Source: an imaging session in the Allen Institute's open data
# Layer 5 cells that prefer a half-strength image

A stronger image is expected to drive the output cells of visual cortex harder. In this mouse, half of the layer 5 pyramidal cells that answered a slowly drifting grating answered best at 20% or 40% contrast. At 80% they gave about half as much, and some gave almost nothing. Other cells took over, so raising the contrast from 20% to 80% changed which cells were active and left the average activity where it was.

Strong gratings had other unexpected effects. When they drifted fast, the population lost its opening burst, and some cells responded only once the grating had gone. When they drifted horizontally, the mouse slowed down. All of this comes from one hour in one animal, and the mechanisms offered below are interpretations.

## The cells and the experiment

Layer 5 is a main exit from primary visual cortex. Some of its pyramidal cells project to other cortical areas and the striatum, and others to the superior colliculus, thalamus and brainstem. Each sends a trunk, the apical dendrite, toward the brain surface. The Rbp4-Cre line used here labels both broad classes, which cannot be told apart in this recording, and is the main evidence for the cells' layer. The cells carried the calcium indicator GCaMP6f, which reports bursts of spikes better than single ones.

A two-photon microscope followed eight stacked planes, 233 to 412 µm deep and 400 µm wide, about 9.5 times per second. The mouse, a 12-week-old male, was head-fixed on a running disc and had no task, so the session says nothing about learning. Gratings drifted in one of eight directions for 2 s, with 1 s of grey between them, and on 25 blank trials the screen stayed grey. One kind of block varied contrast from 5% to 80% at a drift rate of 1 cycle per second (1 Hz). The other, which always came second, varied drift rate from 1 to 15 Hz at 80% contrast. The pair of 14-minute blocks ran twice, with six minutes of grey in the middle, giving about 14 repeats of each grating.

Many neurons crossed several planes. Counted once each, the 321 outlined structures yielded 89 clearly active cells, at depths of 285 to 383 µm. Gratings excited 76 of them. Most were sharply tuned for orientation, as is usual here. Response sizes are given in SD, the standard deviation of each cell's own signal over the session. Shaded bands and error bars in the figures are standard errors.

## Contrast decides which cells respond

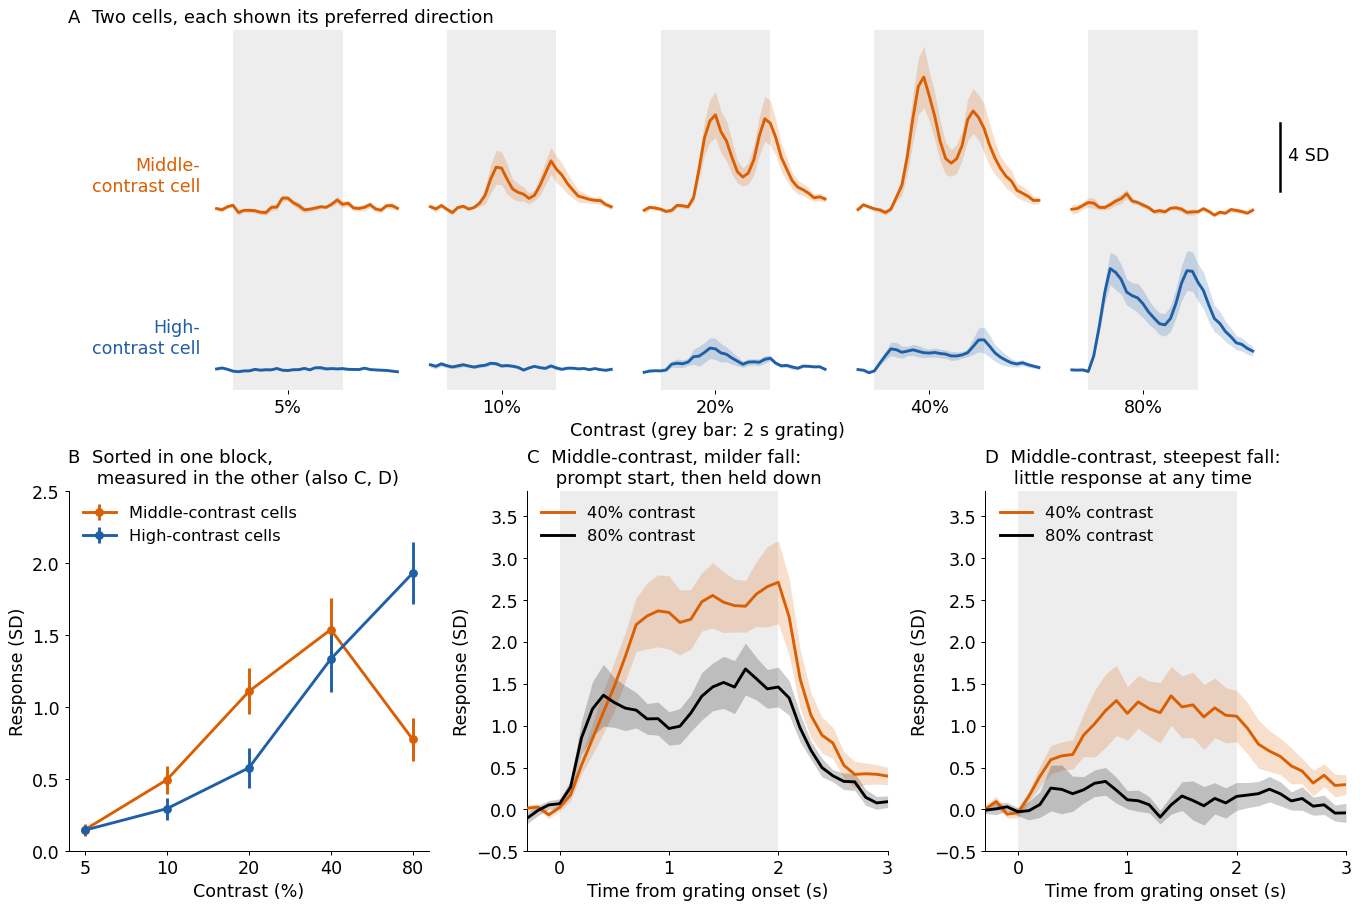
Of the 69 cells excited in the contrast blocks, 28 peaked at 80% contrast, 34 at 20% or 40%, and seven at 5% or 10%. I call the first two groups high-contrast and middle-contrast cells, although they may be parts of a continuum. Among the 34 middle-contrast cells, 23 lost more than half of their best response at 80%, and 13 lost more than four fifths.

Noise can put a false peak in a flat curve, but these preferences lasted. Cells picked as middle-contrast in one block gave, in the other block, 0.8 SD at 80% against 1.6 SD at their preferred contrast. Each cell's leaning toward middle or high contrast was similar in the two blocks, which began 34 minutes apart (rank correlation 0.80). With all directions pooled, 21 of the 69 cells responded significantly more to 20–40% than to 80%, and 20 did the reverse. The fall was the same with or without correction for the glow of surrounding tissue. The two groups were intermingled in depth.

Their changes nearly cancelled. The average response of all cells to all directions was 0.03, 0.07, 0.18, 0.23 and 0.18 SD across the five contrasts. The final dip was clear only in the first block, so the safe conclusion is that average output levelled off from about 20%.

The pattern across cells kept changing. Patterns evoked by the same contrast in different blocks correlated at 0.60 for 20% and 0.71 for 80%, but the patterns for 20% and 80% correlated with each other at only 0.31. Direction could be read from the population on about a third of single trials at the faintest contrast, 75% of trials at 20% contrast and 86% at the strongest, where chance is 12.5%. A readout fitted to the strongest gratings did worse at 20% contrast, getting 45% to 67% right depending on how it was built. Individual cells did not change their tuning: of 20 that responded well at both contrasts, 19 kept the same orientation. A downstream neuron could therefore learn something about contrast from which of these cells are active.

This differs from a published survey using the same mouse line and similar gratings (Millman and colleagues, eLife, 2020). There, layer 5 cells almost exclusively preferred high contrast, and very few neurons preferred intermediate contrast. That study classified cells by fitted curves, so the fractions are not strictly comparable. This mouse also ran almost constantly. One session cannot show whether state, sampling or the individual animal accounts for the difference.

## The strongest grating cuts some cells short and barely starts others

Averaged over the middle-contrast cells, the responses to 40% and 80% rose together for the first 0.3 s and had separated by 0.5 s. That shared start came from the cells with a milder fall (panel C above). They rose at least as promptly at 80% as at 40%, then stalled near 1.3 SD while the 40% response climbed to about 2.4 SD. Cells that lost more than four fifths of their response gave little at any time (panel D). Around 0.3 s after onset they had reached only 0.2 SD at 80%, against 0.5 SD at 40%.

Middle-contrast cells were also the slower group. At their preferred contrast they reached half of their peak in a median of 0.59 s, against 0.25 s for high-contrast cells. Some of that gap may reflect the weaker stimulus. With both groups at 40% contrast, the times were 0.62 and 0.38 s, a difference just short of significance. All these times include the lag of the indicator. They also depend on when a bar reaches the cell's receptive field, because about a third of the excited cells, like both in panel A, clearly pulsed once per cycle of the grating.

One possible mechanism is inhibition that is recruited only by strong, large stimuli. It would have to arrive after the first excitation in some cells and keep pace with it in others. The same survey found that somatostatin interneurons respond at high contrast, whereas VIP interneurons, which inhibit them, respond at low contrast. A middling grating could thus excite a pyramidal cell while leaving that inhibition weak, and let activity build. No interneurons were recorded here, and the fall could also be inherited from the upper layers.

## The mouse brakes for horizontal motion

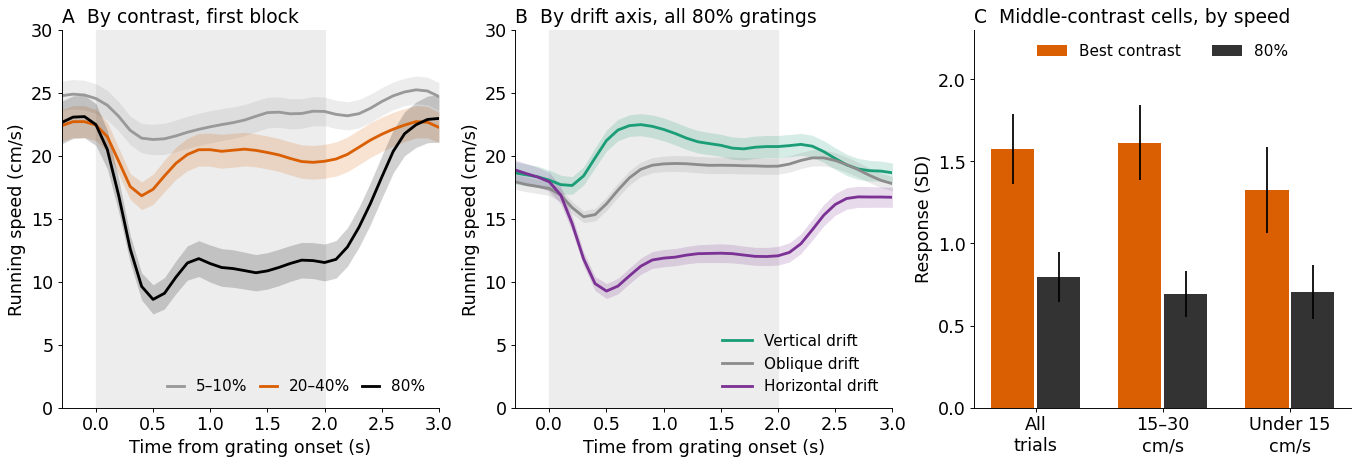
The mouse was moving 92% of the time, at a median of 19 cm/s over the session, and the gratings changed its pace. In the first block, an 80% grating slowed it from 23 to 9 cm/s within half a second. Faint gratings had much less effect. In the second contrast block the same strong grating slowed it only from 18 to 14 cm/s, which suggests habituation.

A dependence on the axis of motion persisted through all four blocks. The mouse averaged 12 cm/s during strong horizontally drifting gratings and about 21 cm/s during vertically drifting ones, with oblique gratings in between. The two opposite horizontal directions slowed it equally, to 12.0 and 12.5 cm/s. The mouse was therefore not simply matching its pace to the flow. One guess is that horizontal motion triggers an attempt to turn, which a head-fixed animal on a disc expresses as slowing.

Braking is the obvious rival explanation for the middle-contrast cells, because running is known to enlarge visual responses. It did so here: in the first half of the session, responses on the few stationary trials were about a third smaller than during running. Once the mouse was moving, extra speed added little. Speed accounted for a median of 0.4% of a cell's variation between repeats of a grating.

The fall at high contrast survived comparison at similar speeds. The response to 80% was 51% of the preferred response over all trials, 43% on trials at 15–30 cm/s, and 53% on slower trials. It was 56% on trials in which the mouse did not brake. Slowing therefore does not explain the fall. Changes in pupil size or eye position remain possible contributors, because neither was available.

## Fast gratings evoke no opening burst and leave a rebound

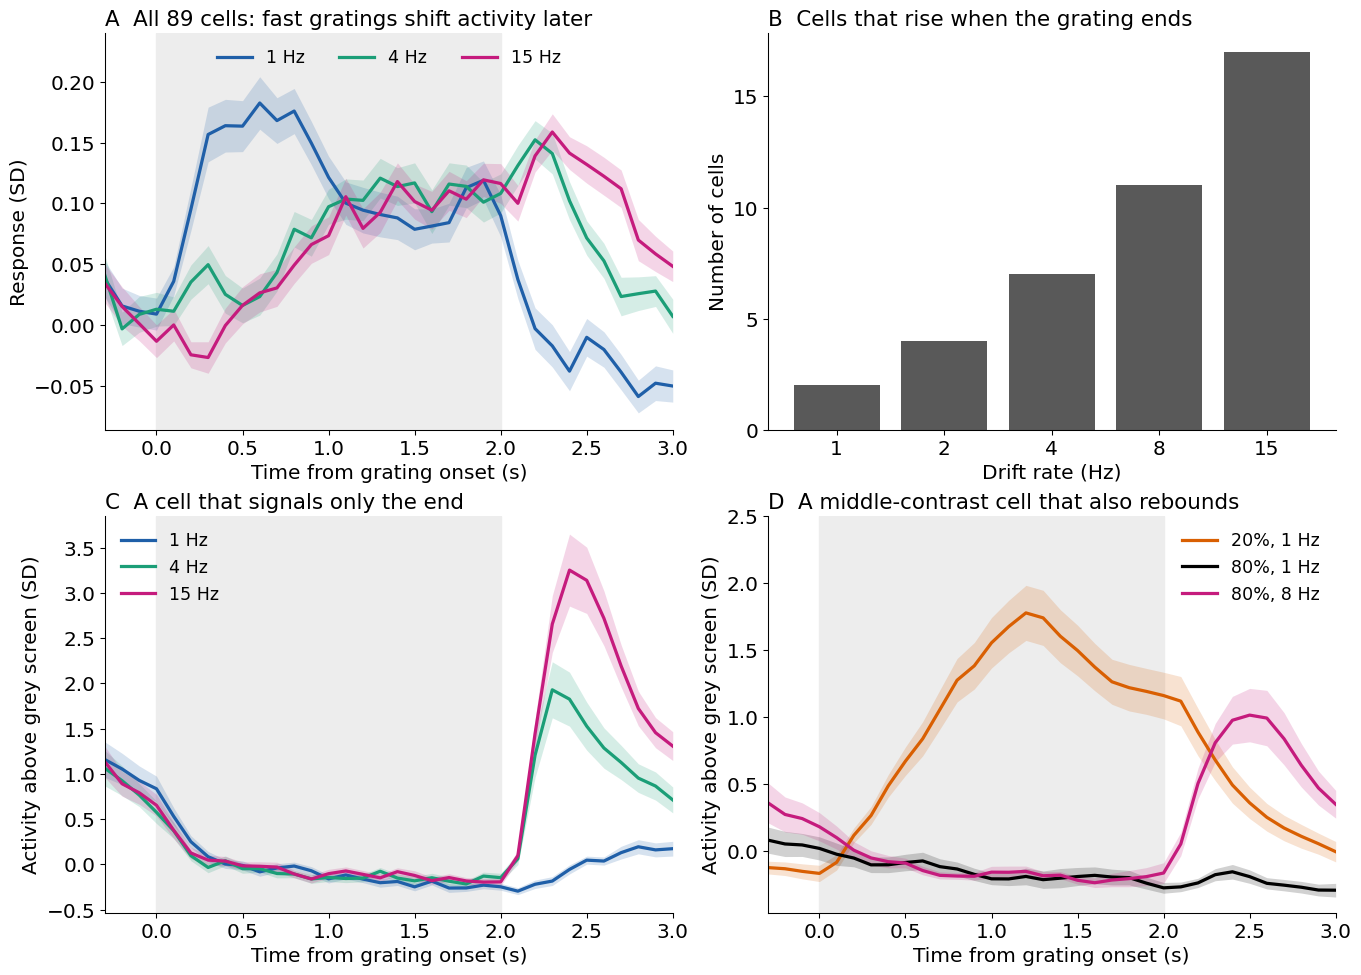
Slow drift suited the largest share of cells. Of 62 cells excited in the drift-rate blocks, 29 preferred 1 Hz, and the rest were spread over the faster rates, including ten at 15 Hz. Direction could be read from the population on 95% of trials at 1 Hz and, depending on the readout, on 50% to 70% at 15 Hz.

Slow gratings opened with a burst of population activity that fast gratings lacked. Between 0.2 and 0.5 s after onset, average activity was 0.15 SD at 1 Hz, 0.03 SD at 4 Hz, and about zero at 8 and 15 Hz. By the last half second of the grating, all five rates gave much the same level, 0.09 to 0.13 SD. The mouse ran more slowly at 15 Hz than at 2–4 Hz, 14 against 21 cm/s, but the burst was missing on fast and slow trials alike.

The flat start hid opposite changes. Within half a second of a 15 Hz grating appearing, 14 cells had risen and nine had fallen. Cells preferring 4 Hz or more did build up more gradually, taking a median of 0.80 s to reach half of their peak, against 0.45 s for cells preferring slower drift. Among 16 cells that answered both slow and fast gratings, only nine were later for the fast ones. The slow climb may therefore owe more to which cells are recruited than to a slowing of every cell.

When the grating vanished, activity rose in 21 of the 89 cells. This depended steeply on what had just been shown: two cells rose after 1 Hz, four after 2 Hz, seven after 4 Hz, eleven after 8 Hz and seventeen after 15 Hz. The rise was half complete a median of 0.21 s after the grating ended. In 16 cells it overshot the level seen during prolonged grey, so it was more than a return to rest. Every cell that rose after fast gratings in one block also did so, on average, in the other. The rise followed all eight directions and was the same size whether the mouse sped up, slowed down or held its pace.

Six of these cells showed no reliable excitation during any grating. The one in panel C was quiet throughout the stimulus and became active in the gap; its raised starting level is the tail of the previous rebound. The cell in panel D responded strongly during a 20% grating, not at all during an 80% one, and again after a fast 80% grating ended.

Rebounds occurred in 12 of the 41 cells preferring less than 80% contrast and in two of the 28 high-contrast cells. That link is weak evidence for a shared mechanism. The relation between contrast preference and rebound size disappeared among cells with similar signal strength and similar activity during the grating.

My reading is that fast, strong gratings excite some cells while inhibiting others, which are released when the screen goes grey. Suppressed cells stayed down for as long as a fast grating lasted. Many layer 5 cells have a current, activated by hyperpolarisation, that favours firing on such release. An off response passed up from the retina or thalamus would look similar.

## Some cells prefer an empty screen, and few ignore it all

Thirteen cells, 15% of the sample, were less active during 80% gratings than on blank trials. Their mean activity was 0.54 SD on blanks, 0.44 SD during the long grey period and 0.15 SD during strong gratings. Eight of them were excited by some weaker grating, and eight rose at the end of a grating. None was a high-contrast cell. Their ongoing activity exposes a suppression that would be invisible in a silent cell. It may be the same suppression that limits the middle-contrast cells.

Only six of the 89 cells were neither clearly excited, suppressed nor active at offset. Counting excitation alone would have labelled 13 as unresponsive. The six had occasional calcium transients and may need features that these gratings lack. The true share of unresponsive cells is probably higher, because cells that rarely fire are hard to find by their fluorescence.

## Responses wane with stimulation and recover after rest

One stimulus, the 80% grating at 1 Hz, appeared in both kinds of block. It evoked an average of 0.18 SD in the contrast blocks and 0.12 SD, about a third less, in the drift-rate blocks that followed them. Across the four blocks the response went down, up after the six minutes of grey, and down again, at 0.17, 0.13, 0.19 and 0.11 SD, which a steady fading of the signal cannot produce. The difference remained on running trials alone.

The uniformly strong gratings of the drift-rate blocks need not be the cause. The response had already fallen from 0.24 to 0.15 SD between the two halves of the first contrast block, although it held steady in the second. Once time since the last rest was allowed for, the kind of block made no detectable difference.

Contrast did matter from one trial to the next. Within the contrast blocks, the response to gratings of 20% or more fell from about 0.22 SD after a 5% grating to 0.17 SD after an 80% one. The contrast of the following grating had no such relation, as it should not.

This carry-over looks like contrast adaptation, in which recent strong input lowers gain through synaptic depression and slow potassium currents. The slower decline could be adaptation too, or waning arousal. Adaptation from earlier trials cannot explain the middle-contrast preference, because contrasts were mixed in random order.

## The apical trunk carries the cell body's message

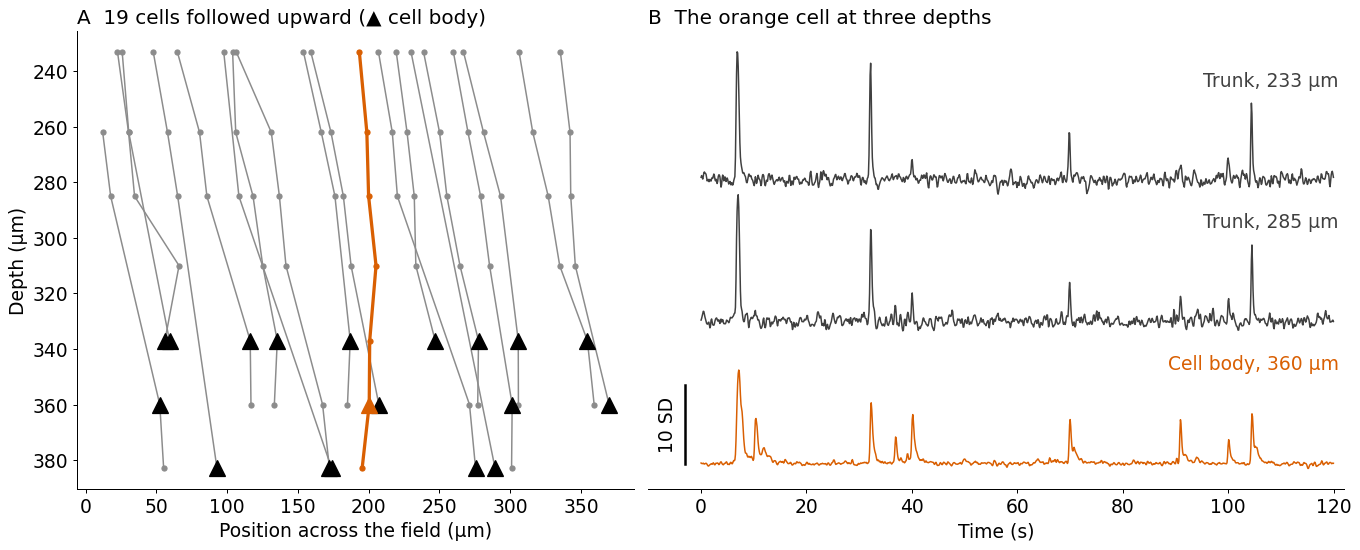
The upper planes mostly held dendrites of the cells below. Of 53 active structures in the two shallowest planes, 47 shared their trial-to-trial fluctuations with a deeper cell. Linked by activity and proximity, they formed nearly parallel, slightly leaning columns, as apical trunks should. Nineteen cells had a clear trunk signal about 100 to 150 µm above the cell body. Because trunks were recognised by shared activity, any that acted independently would have been missed.

Of 1,549 trunk transients, 92% coincided with a transient in the cell body. Chance would give about 7%, and a shared response to the same grating about a quarter. In the other direction, a typical trunk showed 65% of its cell body's transients and 96% of the largest quarter. Trunk signals were briefer, falling by half in 0.20 s against 0.29 s. Trunk and cell body preferred the same gratings, with a median tuning correlation of 0.76. In 11 middle-contrast cells, the response to 80% was a median of 21% of the best response in the cell body and 27% in the trunk. That agreement across planes also argues against brain movement as the cause of the fall.

The probable source is spikes travelling back from the cell body into the dendrite. Francioni, Padamsey and Rochefort (eLife, 2019) found similarly strong but one-sided coupling in layer 5, with small events fading along the dendrite. Here the evidence for such filtering is weak. Small events were disproportionately reduced in only ten of 17 trunks, and the trunk signals were noisier, so many missing events may simply have gone undetected. The distant tufts, where independent dendritic activity is more plausible, lay above the imaged volume.

A trunk could be followed for at least 75 µm in 16 of the 34 middle-contrast cells and only five of the 28 high-contrast cells. This invites the guess that middle-contrast cells are the thick-trunked neurons that project below the cortex. They also had stronger signals, however, and fewer of them lay near the top of the stack, both of which make a long trunk easier to find. Identifying their projection targets would settle whether faint and strong images leave this cortex by different routes.

